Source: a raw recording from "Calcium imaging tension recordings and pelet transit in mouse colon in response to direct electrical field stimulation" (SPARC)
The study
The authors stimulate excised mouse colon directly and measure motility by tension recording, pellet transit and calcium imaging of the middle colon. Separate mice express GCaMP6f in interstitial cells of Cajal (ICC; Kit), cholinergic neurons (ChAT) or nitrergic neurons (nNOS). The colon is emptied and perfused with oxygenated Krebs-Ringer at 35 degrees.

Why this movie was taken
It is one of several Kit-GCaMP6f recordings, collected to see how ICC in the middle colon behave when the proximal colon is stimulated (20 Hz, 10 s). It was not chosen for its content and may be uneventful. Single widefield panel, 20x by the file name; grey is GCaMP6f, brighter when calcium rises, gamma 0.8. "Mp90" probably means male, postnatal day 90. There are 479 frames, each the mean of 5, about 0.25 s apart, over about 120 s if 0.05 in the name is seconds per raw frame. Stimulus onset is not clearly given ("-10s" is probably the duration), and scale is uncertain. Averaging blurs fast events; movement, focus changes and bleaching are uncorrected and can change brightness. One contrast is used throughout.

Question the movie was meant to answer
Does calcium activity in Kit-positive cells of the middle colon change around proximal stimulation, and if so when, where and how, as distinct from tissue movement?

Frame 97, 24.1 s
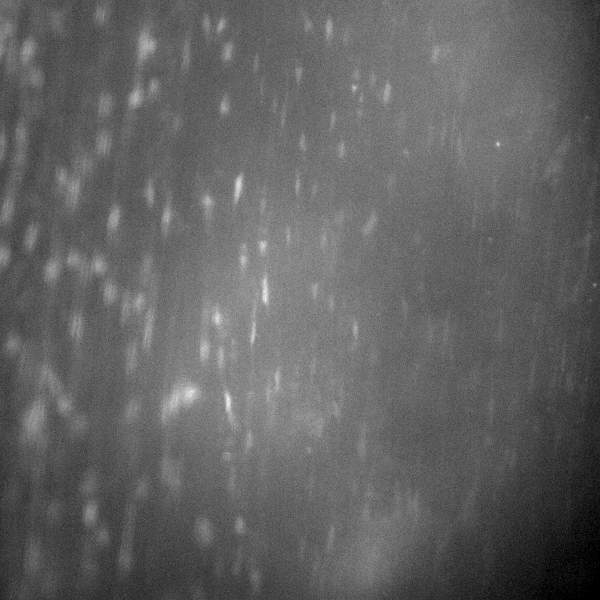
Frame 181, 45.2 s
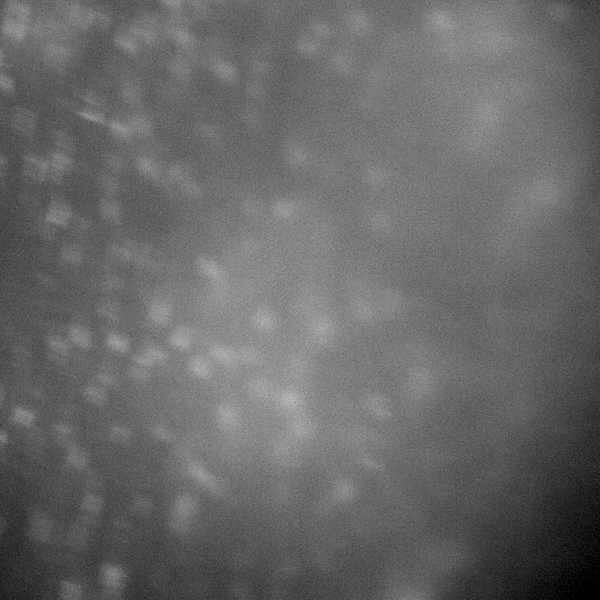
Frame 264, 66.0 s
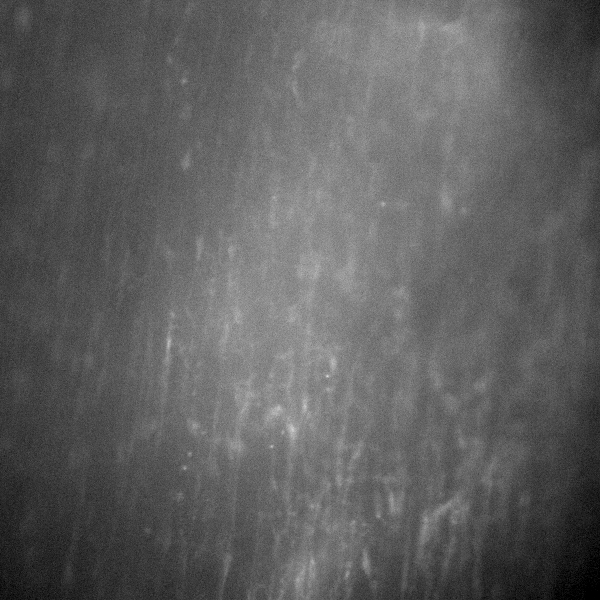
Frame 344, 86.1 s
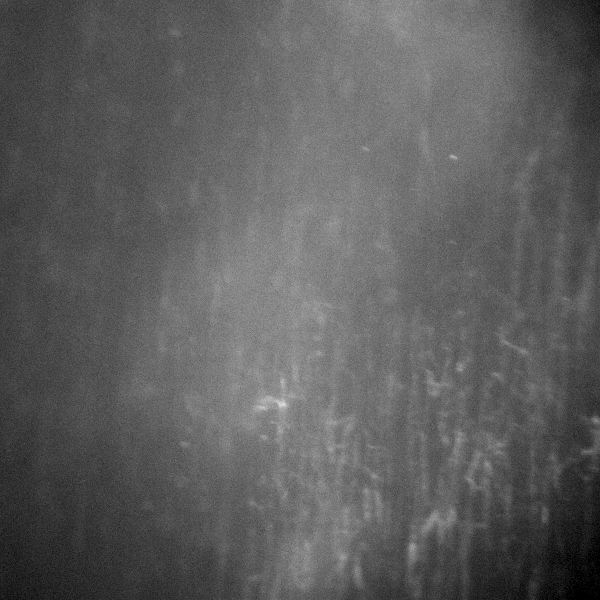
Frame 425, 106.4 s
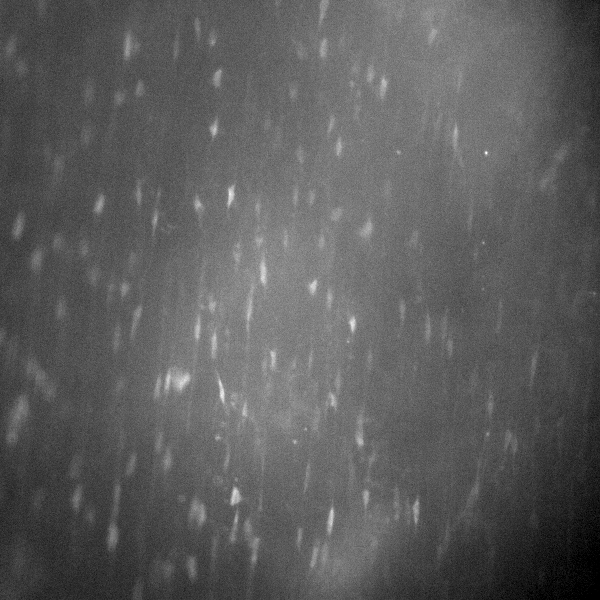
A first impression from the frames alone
A branch tuft on the far side of one cell lights early, ahead of the tissue between it and the incoming wave. Seen: at 37.7 s the second flank is active and the tissue between is dark, yet this cell's tuft already glows faintly while its body is hardly visible. At 6.8, 82.1 and 86.1 s the tuft and body are lit while most neighbours are not, and parts of the cluster glow early again at 99.4 and 116.5 s. The tuft extends away from the flank, so a simple row-by-row relay through focused cells should reach it after the body and near-side branches. The site keeps its lead across the change of route and the strong contraction. Inference: the tuft may be a low-threshold initiation zone, receive a hidden fast path from ICC at another depth, or be a favoured nerve contact. The notes reported the cell's early firing, but not that the lit processes lie on the side away from the wave.

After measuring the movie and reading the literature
One gut pacemaker cell's branches fire early
In one mouse colon, a small curled tuft of branches on one pacemaker cell lit before the tissue right beside it in all 21 calcium waves measured, and in 5 of them it lit while the measured tissue towards the incoming wave was still dark, although the tuft sits on the far side of the cell from the wave.

What could not be tested comes first: no raw-rate frames, depth, voltage or drugs were available, so the cause is open. Two measurements also went against the first reader. At 20% of each region's own rise, the tuft leads the more distant tissue towards the wave (81-131 px) in only 10 of 21 waves. Its lead over its own body, 21 of 21 by that measure, falls to 11-14 of 21 when both must rise by the same absolute amount.

The narrower finding is firm. Interstitial cells of Cajal (ICC) pace the colon, and here calcium waves cross their network about every 4-5 s, mostly from the right. A curled tuft of branches on the left of one mid-field cell lights before the tissue immediately to its right (31-81 px) in 21 of 21 waves, at every threshold tried. Because the site was picked for looking early, I tested 5,663 other positions: 6 led in all seven early waves, and none matched its median lead of 0.28 s. In 5 of 21 waves the tuft is lit while all three measured regions towards the wave are still dark. At frames 127-131 the order is plain: tuft, arch, body, then neighbours. After the strong contraction, in sharper focus, curled branches again precede the body.

Could processing have made this? Averaging five raw frames blurs time by 0.25 s, about the size of the usual lead, so exact times are unsure. It cannot advance one site by the three frames of solitary firing at 127-129. Widefield projection could merge two cells at different depths; the arch looks continuous but that is not proof. Later waves are placed less exactly.

Part is ordinary. Processes precede bodies in other cells by a median 0.02-0.21 s. The nearest paper, PMC7806270, shows colonic ICC waves built from 5-12 firing sites per cell, the earliest events being blocked by a calcium-channel blocker. It reports a firing order that changes from wave to wave; what remains new is one site that is early against its neighbours every time, on the side away from the wave.

My reading is a low-threshold initiation zone in one cell (about 55%, inferred). Main rival: near-simultaneous electrical spread that triggers the most sensitive cell first. A hidden path or nerve contact is not excluded. Nothing shows that this site drives the network. It is one site in one animal; 0 of 3 other Kit movies showed its equal, a weak negative because they move. The probable source paper (PMC11937701) gives only averaged ICC signals in what I read.

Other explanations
1. Fast electrical spread: a slow wave reaches the whole area almost together and this cell's calcium release is the most sensitive (about 25%). For: flank ahead in about half the waves at 20% of own rise; processes precede bodies generally. Against: 5/21 waves with the tuft alone, though voltage could be silent in calcium. It shades into the favoured reading.
2. Hidden fast path from ICC at another depth or outside the view (about 10%). For: widefield. Against: tuft and body sharp together at 398; no haze seen arriving first. Not excluded.
3. Favoured nerve contact (about 5%). Against: leads in rhythmic waves before and after the contraction; the probable source paper says small rhythmic movements persisted in tetrodotoxin. Not tested here.
4. Tuft and body belong to different cells (about 20%, overlapping the others). Against: the arch looks continuous with the body at 128-130 and 398. Not proven in widefield.
5. Artefact of brightness, drift, focus or chance selection (below 5%). Brightness matters for tuft versus body, not for tuft versus neighbours. The site was chosen because it looked early; the null of 5,663 sites addresses that.

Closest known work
PMC7806270, opened in passages, is nearest. Same: Kit-iCre-GCaMP6f colonic ICC, waves about 15 per min, stellate cells with 5-12 firing sites each, earliest events blocked by nicardipine. Differs: proximal colon, mostly isolated submucosal networks, and the firing sequence of sites changed from wave to wave. Left as new: one fixed site that leads its immediate neighbours in 21/21 waves, from the side away from the wave, and fires alone in 5/21.
PMC4740389, opened in passages: coupled-pacemaker model in which local spots of higher natural frequency can entrain neighbours; tissue scale, no calcium in branches.
PMC7316801, opened in passages: Kit-Cre-GCaMP6f ICC in the anal sphincter, two calcium patterns; no fixed leading branch in passages read.
PMC11937701, opened in passages: probable source paper, averaged ICC signal only.

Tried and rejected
Tuft first of every region in every wave: rejected, 7/21 at 20% of own rise, 13-17/21 at absolute rises. Tuft always before body: narrowed, 21/21 relative but 11-14/21 absolute. Tuft-before-body as unique: rejected, other cells do it. Onset maps at 30%: too noisy after the contraction. Candidate in 22_0518: rejected, 7/14. Leading tiles in 22_0517 and 22_0516 lie mostly at edges or on ring-shaped particles. Own clock, from the long lead after the longest interval: one wave, shared term, not claimed. The first reader's wording that the flank is already active: not in every wave (5/21 alone). Stimulus dependence: not testable, onset unknown.

